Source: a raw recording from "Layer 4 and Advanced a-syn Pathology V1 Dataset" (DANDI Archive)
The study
The authors injected alpha-synuclein preformed fibrils, which seed Lewy-like aggregates, into mouse primary visual cortex (V1) and imaged neuronal calcium there in vivo, in layer 4 at 3-6 months and in another mouse line at a later stage.

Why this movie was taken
It is one of many runs collected to follow V1 activity over months. This is a spontaneous activity run in live Scnn1a-Cre:GCaMP8s mouse 1160, 5 months after injection; the file does not say whether fibrils or control were injected. Two-photon imaging of GCaMP8s, targeted mainly to layer 4 excitatory neurons; it brightens when they fire and does not label aggregates. Left: fluorescence, fixed contrast. Right: same field, dF/F above each pixel's 30th percentile in the clip, black 0% to white +70%; fine speckle is noise, embossed edges are tissue motion. Recorded at 10 Hz, 4 raw frames averaged per frame (0.4 s); 150 frames, 0-59.6 s, an excerpt (raw frames 1947-2546 of 3000). Frames rigidly aligned (largest shift 3 px), smoothed; bleaching not corrected. Scale not recorded; the picture may be rotated or mirrored.

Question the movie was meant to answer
Without a listed stimulus, which cells change in brightness, when, how often, and separately or together?

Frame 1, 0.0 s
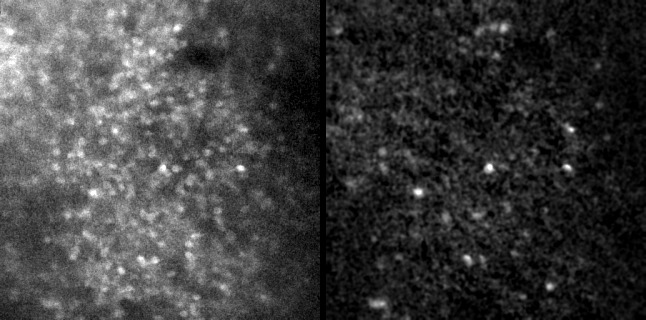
These are mostly excitatory layer 4 neurons in the visual cortex of a live mouse, packed as small, round cell bodies. In V1 generally, such cells receive thalamic input and excite each other and the upper layers, while unlabelled inhibitory interneurons keep their firing sparse. When a neuron spikes, calcium enters through voltage-gated channels and binds GCaMP8s, which brightens within tens of milliseconds and fades over a few hundred, so each 0.4 s frame sums brief bursts rather than resolving single spikes. The dark gap among the cells is probably a blood vessel, whose haemoglobin absorbs light.

With no listed stimulus, the run asks which neurons fire on their own and whether they do so together. Alpha-synuclein aggregates could disturb this by altering synaptic release or excitability, but they are not labelled and this mouse's injection is not stated.

At this moment the network is sparsely active. Only about half a dozen scattered cell bodies stand well above their own baseline, with a few weaker ones, while most of the many visible neurons stay near theirs. Several of these cells are also bright in raw fluorescence, but resting brightness also depends on GCaMP expression, so dF/F is the better guide to firing. One frame cannot show whether they started together.

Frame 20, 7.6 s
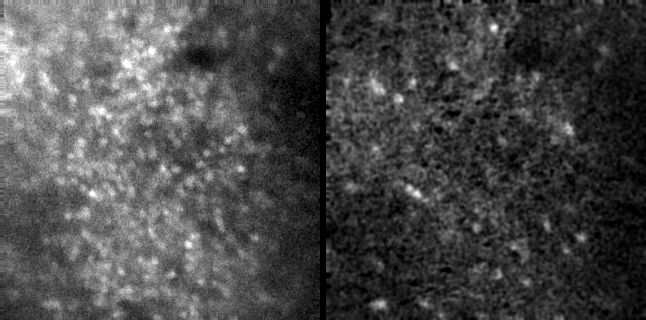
Individual neurons are firing on their own schedules rather than the whole network switching on together. One cell left of and just below the centre stays bright from the start, holds a high level through about 5 s, and has only about halved by 7.6 s. Because GCaMP8s decays within a fraction of a second to about a second, such a signal probably reflects repeated spiking, not one slow decay. A central neuron instead wanes over the first 5 s, with a brief dip at 2.4 s, then rises again at 6.0-6.4 s and is dim by 7.6 s. Of two neighbours beside the vessel, one holds its level past 6.4 s while the other declines from about 4 s, so adjacency does not make them fire alike.

Around 6.0-6.8 s about a dozen additional scattered cells rise, perhaps from shared thalamic or arousal-related input, though most neurons still do not join. Sharp spots appear at the upper left by 6.8 s, just before the tissue moves. By 7.6 s cell bodies are blurred, so the later diffuse rise and any new spots cannot be read safely as firing. The animal may have moved, but behaviour is not shown.

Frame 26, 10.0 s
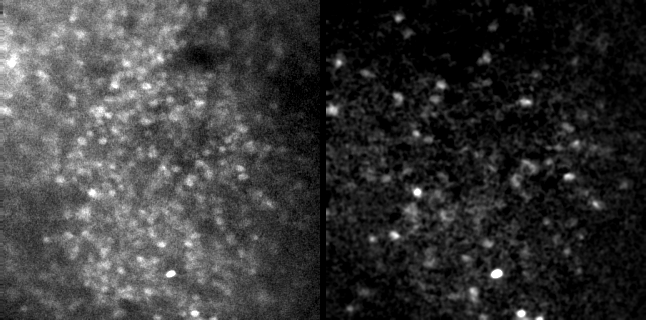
A large scattered subset of neurons is recruited together at 8.8-10.0 s, the broadest co-activation so far. Some 35-45 cell bodies are up at 9.6 s, against about a dozen at 6 s, and more of them start within about a second than independent firing would be expected to give. Shared thalamic, arousal-related or recurrent drive is a plausible cause. The recruitment follows the tissue movement at 7-8 s, so the animal may have become active, but behaviour is not shown.

A cell near the bottom of the field brightens weakly at 8.4 s, dips, then jumps by 9.2 s and is still rising at 10.0 s. A neighbour at the lower edge rises at the same time. Both are probably firing repeated spikes. A thin process lights up faintly between them at 9.2-9.6 s, perhaps a dendrite filling with calcium, but this does not show that they are connected.

Members differ in timing. Two adjacent cells right of centre peak at 9.2 s and are faint by 10.0 s, a cell farther right, active from 8.0 to 8.8 s, is already fading, and several others, including one at the lower left, peak only at 10.0 s.

The diffuse rise at 9.2-9.6 s may be neuropil activity. The new cell signals are compact, and many outlast it, so they are not produced by it.

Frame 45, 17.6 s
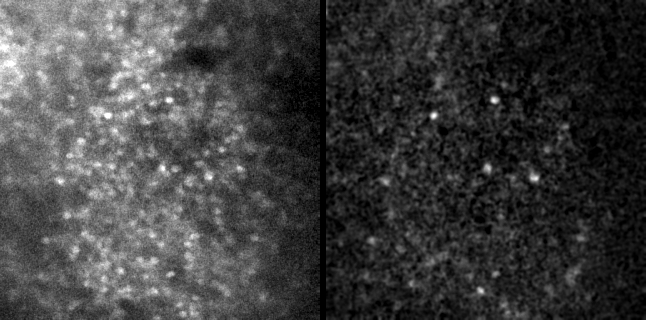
The broad recruitment of 9-10 s drains away within about a second, and activity passes to a different sparse set with no further network-wide burst. The bright cell near the bottom peaks at 11.2 s, falls to under half by 13-14 s, lingers on a plateau to about 15.6 s and is weak by 17.6 s. That plateau suggests further spiking and argues against one simple indicator decay. Its lower-edge neighbour peaked at 10.0 s and fades steadily over the next 3 s, so the two started together but ended separately. The bright left-hand cell below centre holds until about 12.4 s before fading.

A cell beside the vessel is active again at 12.4-14.0 s. By 15.2 s three upper cells are bright together, although they rose at different times between about 12 and 14 s. One fades by 16.4 s, while two stay active through 17.6 s. Two cells near and right of centre are then up at 16.4 s and remain active. Shared input or local excitation could produce such overlaps, but so could chance.

The field-wide dip at 11.2 s may be a lull in neuropil activity or a drop in recording brightness. It makes active cells look fainter than they are.

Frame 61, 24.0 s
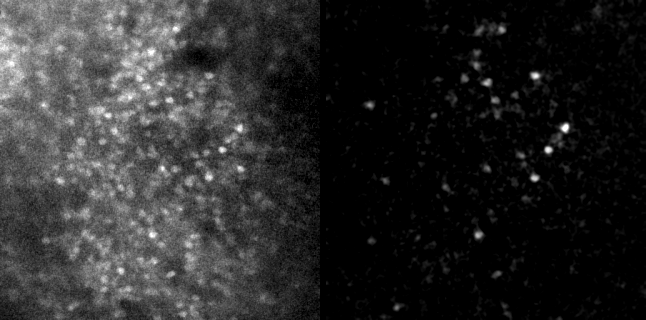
Firing shifts through two more small sets of neurons, and by 24.0 s several cells right of centre and below the vessel are active together. The central cell keeps a steady signal until about 21 s and then weakens. A lower cell peaks at 18.8 s, and one at the top of the field is strong from 19.6 to about 21.6 s. A cluster of cells at and right of the centre rises at 20.0-21.6 s, its strongest member peaking at 21.2 s, while diffuse signal is high. Two neighbouring cells farther right rise from 22.0 s and are brightest around 23.6-24.0 s. The cell below them, already active at 17.6 s, dims and then brightens again, so it probably fired a second bout. This staggered build-up could reflect shared input or local excitation, but chance overlap remains possible.

A patch broader than one cell body glows in the lower field at 22.0 s and is gone by 22.8 s, perhaps local neuropil or an out-of-focus cell. The signal between cells falls abruptly at 22.4 s and again at 24.0 s. Reduced neuropil activity or a drop in recording brightness could explain this. The pattern of resting cells hardly changes, which argues against a focus shift.

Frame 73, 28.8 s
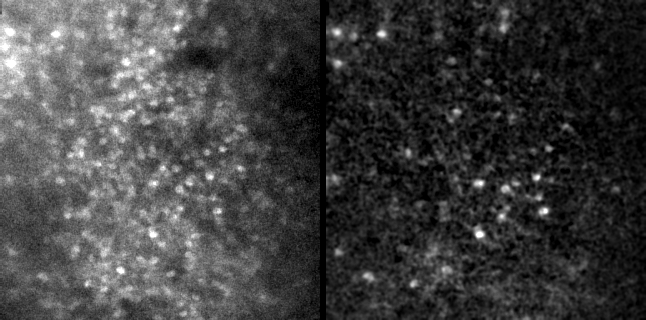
Layer 4 firing thins out and then resumes in a different, spatially scattered set of neurons. Of the right-hand group active at 24.0 s, the two strongest cells stay bright to 25.6 s, while another joins at 24.8 s and lasts about 2 s. The central cell flares again at 26.0 s. The right-hand group has weakened by 26.4 s, though its lowest member keeps a modest signal, so it probably continued to spike. A cell at the left edge is active at 27.2-28.0 s and then fades.

By 28.8 s about five cells below and right of centre are bright, most of them dim 0.8 s earlier. One near the lower centre had faded by 26.4 s and already recovers at 28.0 s, so it fired a second bout. New compact signals also appear at the upper left and lower left. Shared thalamic, arousal or recurrent drive could produce such close onsets, but their number is no greater than independent firing could give. The accompanying diffuse rise could be neuropil activity or a fluctuation in recording brightness, and most neurons still do not join.

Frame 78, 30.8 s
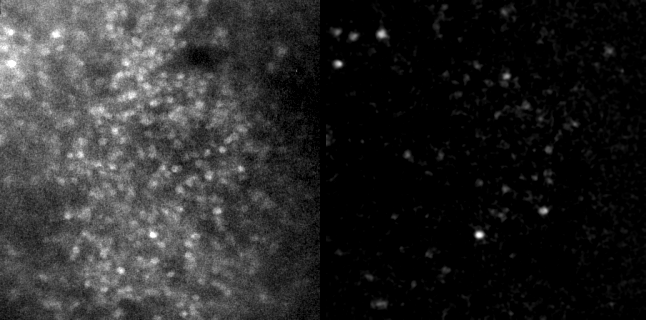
The brief co-active group breaks up: neurons that were bright together at 28.8 s stop at different times. Most of the cells below and right of centre weaken by 29.6 s, in keeping with short bursts followed by calcium clearance and GCaMP8s decay. Two do not follow. The lower-centre cell stays strong through 30.8 s, nearly 3 s after its recovery, and the lower-right cell holds its level almost as well. Both probably keep spiking, so any shared drive at onset did not set a common duration.

A cell just below the vessel peaks at 30.0-30.4 s and then fades, while a small cluster left of centre rises only weakly. These look like separate, brief recruitments.

The brightest upper-left spot dips only slightly at 29.6 s and is strongest at 30.4-30.8 s, while a weaker neighbour climbs only by 30.8 s. Their separate courses, with little change in the pattern of resting cells, make firing a better explanation than a focus shift. The fall in signal between cells could be reduced neuropil activity or recording brightness.

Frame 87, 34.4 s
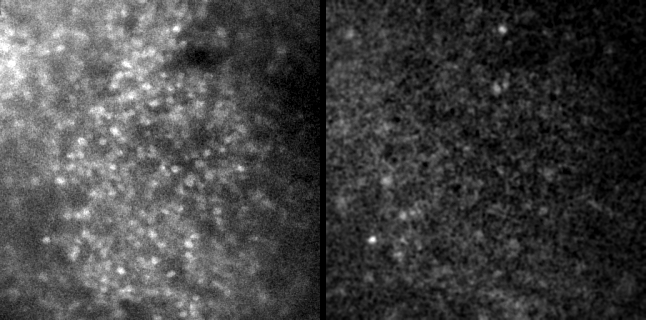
Layer 4 falls into a near-lull, deepest around 33.6 s, before diffuse signal rises and a new sparse set of cells lights up. The lower-centre cell holds to about 32.4 s, then halves by 32.8 s and keeps only a low signal, so its firing probably stopped or tapered after about 4 s. Two cells right of centre switch on at 31.6-32.0 s and stay up to 32.8 s before fading over the next second. A field-wide dip at 32.4-32.8 s makes them look weaker than they are. One cell lower on the right flashes at 33.6 s, but no group joins it.

By 34.0-34.4 s one lower-left cell and one at the upper edge of the vessel stand out, with a pair below the vessel and weaker cells on the left. The accompanying rise between cell bodies appeared within 0.8 s, and could reflect neuropil receiving shared thalamic or arousal-related input, or a fluctuation in recording brightness. The upper-left spots decline separately, the brightest not until about 34 s, which fits firing that ends cell by cell rather than one shift of focus.

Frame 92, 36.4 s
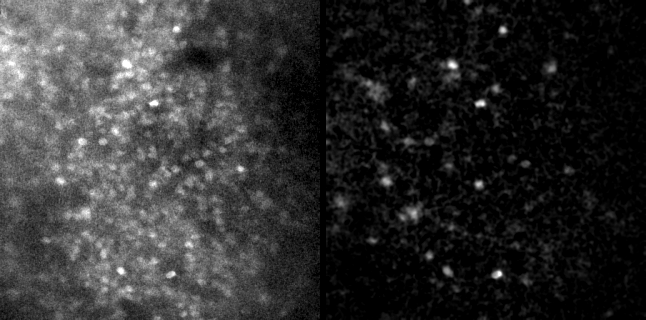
A scattered subset of layer 4 neurons is recruited within about a second, though fewer than at 9-10 s. Between 34.8 and 35.6 s about eight sites brighten: cells left and right of the vessel, one below it, one left of centre, a central cell and two lower cells, plus a broader upper-left patch. The diffuse signal rose first, at 34.0-34.8 s, then fell away by 36.0 s while these cells stayed lit. That order would fit shared thalamic or arousal-related input reaching neuropil before driving a few cells past threshold. However, this many onsets is near what unrelated firing could produce, and the diffuse part may be a fluctuation in recording brightness.

Durations again differ. The left-of-centre cell dims from 35.6 s and one of the lower pair slowly after it, whereas the other lower cell and the cells left of and below the vessel are still up at 36.4 s, probably through repeated spiking. By then another lower cell has switched on and the cell at the vessel's upper edge brightens again. Most neurons remain near baseline.

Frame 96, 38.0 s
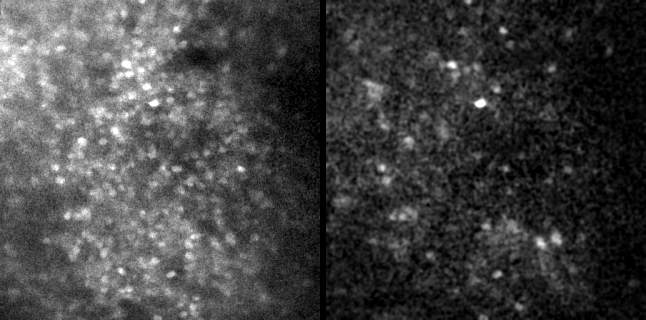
The co-active subset thins, and recruitment shifts to a local cluster of layer 4 neurons in the lower right. The cells at the vessel's upper edge and to its left weaken only slightly at 36.8 s, the central cell is nearly gone by 38.0 s, and the bottom cell dims gradually. The cell just below the vessel holds a nearly constant level through 38.0 s, about 3 s after its onset. That is far longer than GCaMP8s takes to fade after one brief burst, so it points to repeated spiking.

A neighbour of the central cell is active only at 37.2-37.6 s. In the lower right, one cell rises at 37.2 s and peaks at 37.6 s, when two adjacent cells to its right switch on and stay bright. A diffuse patch grows around them, perhaps neuropil or dendrites sharing local input, so this recruitment looks more clustered than the scattered one before. Signal between cells then rises more widely by 38.0 s, which could be neuropil or recording brightness. The resting cell pattern does not change, so a focus shift is unlikely.

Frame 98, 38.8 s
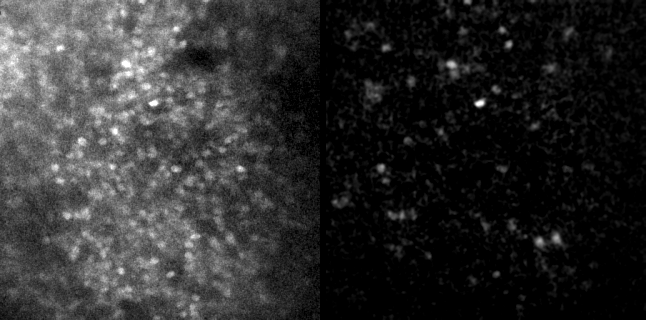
Layer 4 activity contracts as the diffuse signal collapses within 0.8 s, leaving a smaller set of neurons still firing. The cell just below the vessel remains the brightest, more than 3 s after its onset, so it is probably still spiking repeatedly. The two adjacent lower-right cells also outlast the diffuse patch around them, one slightly weaker by 38.8 s, and the bottom cell keeps a low signal. Their cell-body signal therefore does not depend on that patch, although local dendritic input could have helped start it.

At the vessel's upper edge, a second cell, already weakly up, strengthens at 38.4-38.8 s while its neighbour dips only slightly, so both are active rather than one replacing the other. A faint upper-left cell also emerges by 38.8 s.

The diffuse signal falls first in the lower and right field, then in the upper left. Neuropil input could be subsiding unevenly, at a speed GCaMP8s can follow. A uniform change in recording brightness would not by itself give that sequence, and the unchanged pattern of resting cells argues against a large focus shift.

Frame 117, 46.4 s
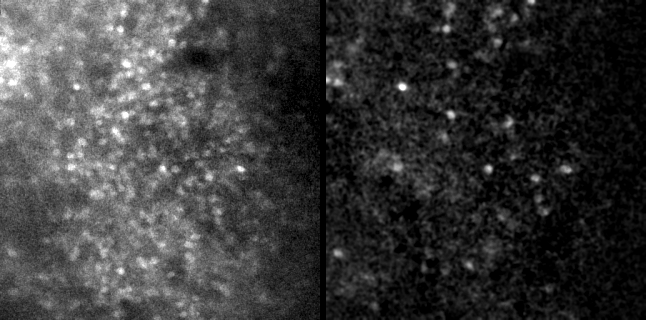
Layer 4 firing passes from long-active neurons near the vessel, through a short bout at its upper edge, to a mostly different set. The cell just below the vessel stays up until about 42-43 s, some 7-8 s after its onset, then fades by 44 s. The cell to the vessel's left brightens again at about 40.0 s with a close neighbour, so it probably fired a second bout. At 41.2-42.4 s two cells at the vessel's upper edge flare together, one of them weakly active at 38.4 s, then decline. By 42.4 s a neuron below and left of the vessel has switched on, and it remains up through 46.4 s, probably through repeated spiking.

The lower-right pair is faint by 40.0 s, and the lower field stays nearly quiet until 46.4 s. Right of centre, a pair of cells switches on at about 45.6 s. At 46.4 s an isolated upper-left cell, dim at 45.2 s, is the brightest, while several cells around and right of centre and two lower ones are also up. Diffuse signal rises at 42.4, 44.4 and 46.4 s. Shared thalamic or arousal-related input to neuropil could explain these rises, but a fluctuation in recording brightness could too.

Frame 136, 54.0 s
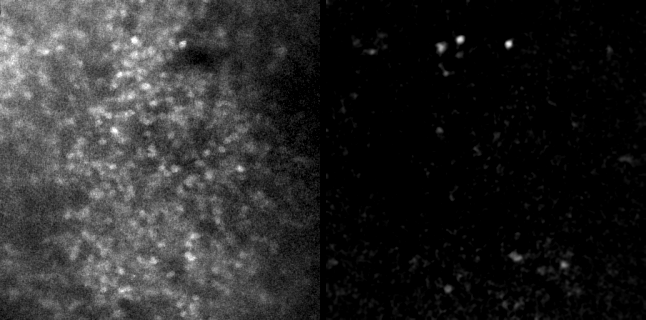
Layer 4 goes from scattered co-activity with strong diffuse signal, through a last wave of recruitment, into a lull in which a few neurons near the vessel keep firing. At 47.6 s the diffuse signal spreads and a broad patch glows below and right of centre without clear cell bodies, which could be dendrites and axons sharing local input, or out-of-focus cells. At 48.0-48.8 s a new set switches on, including two lower-right cells, one farther up on the right, one to the upper left of the centre and a cell below the vessel. By 48.8 s the diffuse signal has collapsed, yet these cells and a central one remain bright. Somatic firing can therefore outlast the diffuse signal, as at 36 s, and the unchanged pattern of resting cells argues against a focus shift.

A cell at the vessel's upper edge, which also flared at 41.6 s, is bright from 50.4 s through 54.0 s, and one to its left from about 51.2 s. Both probably spike repeatedly. Another nearby weakens by 53.2 s, and a close neighbour appears at 54.0 s. A lower cell, strong at 50.4 s, is gone by 52.8 s and weakly back at 54.0 s, perhaps a second bout. Nearly all others stay near baseline, so this local activity does not spread.

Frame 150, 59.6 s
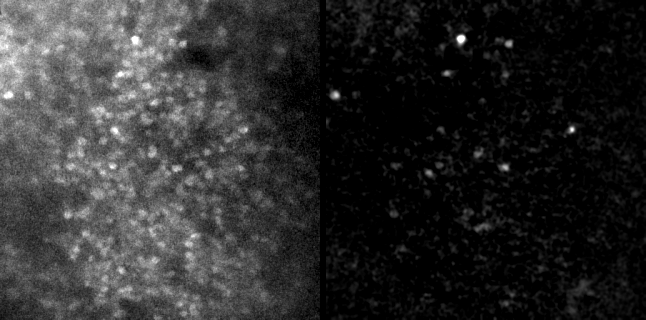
Two neurons near the vessel keep firing through a lull in layer 4, and a new scattered set joins only at the end. The cell at the vessel's upper edge is strongest around 55.6-56.8 s and has fallen to roughly half by 59.6 s, still active more than 9 s after it appeared. The one to its left dips at 54.8 s, recovers and is strong again at 59.6 s. Their different courses argue for separate trains of repeated spikes over a shared focus shift.

Diffuse signal rises across the field at 54.8 s and then subsides, yet only one cell right of centre newly becomes very bright, and it is fading by 56.0 s. Neuropil input or a fluctuation in recording brightness could explain the rise, but it recruits few cells. At 59.2 s a brief, field-wide diffuse pulse comes with a slight tissue shift. At 59.6 s, as it falls, a left-edge cell, one on the right and several weaker central ones light up. This order recalls 34-36 s, but the clip ends before these signals can be followed, so they remain uncertain.

Over this clip, firing is sparse and mostly staggered, with one broad co-activation at 9-10 s, smaller partial ones and some repeat bouts. Without knowing the injection, none of this can be attributed to alpha-synuclein.

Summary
Excitatory layer 4 neurons in mouse V1 normally combine thalamic input with local excitation, while inhibition keeps their firing sparse. Spikes admit calcium, which GCaMP8s reports. Here scattered cell bodies, usually a dozen or two of several hundred, were active at a time while most stayed near baseline, and membership kept changing. Separate bouts dominated at first. After tissue movement at 7-8 s, the broadest recruitment of the clip came at 8.8-10.0 s, with some 35-45 cells up, and drained away by about 11 s. Three upper cells overlapped at 15.2 s, a central cluster at 20-21.6 s and a right-hand group by 24.0 s; a scattered set appeared at 28.8 s. After a near-lull around 33.6 s, about eight sites brightened at 34.8-35.6 s, followed by a lower-right cluster at 37.2-38.0 s. Further sets rose at 46.4 and 48.0-48.8 s. Neurons near the vessel then carried much of the activity to 59.6 s. Signals lasting seconds probably reflect repeated spiking. Diffuse signal waxed and waned by 10% or more within a frame or two. The pattern of resting cells barely changed with it, so neuropil or a fluctuation in recording brightness is likelier than a focus shift.

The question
The movie answers this mostly. Small, scattered subsets of neurons change, mostly at staggered times. One co-activation, at 8.8-10.0 s, contains about twice as many onsets as random timing of the same events would give at most. An excess at 7-8 s is confounded by movement, one near 48 s is borderline, and the overlaps at 28.8, 34.8-35.6 and 46.4 s fall near or within chance. No frame shows the whole network firing together. Some cells recur: the central neuron is active at 0.0-4.8, about 6.4, 16.4-21, 26.0 and 46.4 s, one at the vessel's upper edge at 41.6 s and from 50.4 s, and apparently the same right-hand cell at 0.0 and 59.6 s. A typical bout lasts 1-2 s and the longest about 9 s. Spike rates are not resolved at 0.4 s, tissue motion makes weak events uncertain, and the percentile baseline can hide steady firing. Nothing here tests a fibril effect.

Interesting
1. A few neurons hold activity for 7-10 s: one near the bottom from 9.2 s, one below the vessel from 35.2 to about 43 s, another at its upper edge from 50.4 s to the end. Single-spike GCaMP8s responses are far shorter [PMC10060165], so this could mean sustained drive, high excitability or slow calcium clearance. Prolonged signal is fairly certain, its cause is not. Targeted electrical recording with imaging would separate these.

2. Diffuse signal rose before scattered cells at 34.0-35.6 s and pulsed just before the last onsets at 59.6 s, yet recruited few cells at 54.8 s. In mouse V1 generally, neuropil fluctuates coherently over at least 200 micrometres [PMC5519560], so it may prime firing without determining it. Confidence is low, because resting cells brighten nearly in proportion and a recording fluctuation could contribute. A calcium-independent second label, laser-power monitoring, and pupil and running records would help.

3. Neurons that started together stopped separately (9.2 and 35.2 s), while a lower-right trio was recruited side by side at 37.2-37.6 s. Shared onset drive with cell-specific persistence is possible, with moderate confidence in the timing but low in the mechanism. Shuffled-timing tests over the full run with movement records, then single-cell photostimulation, could test coupling.

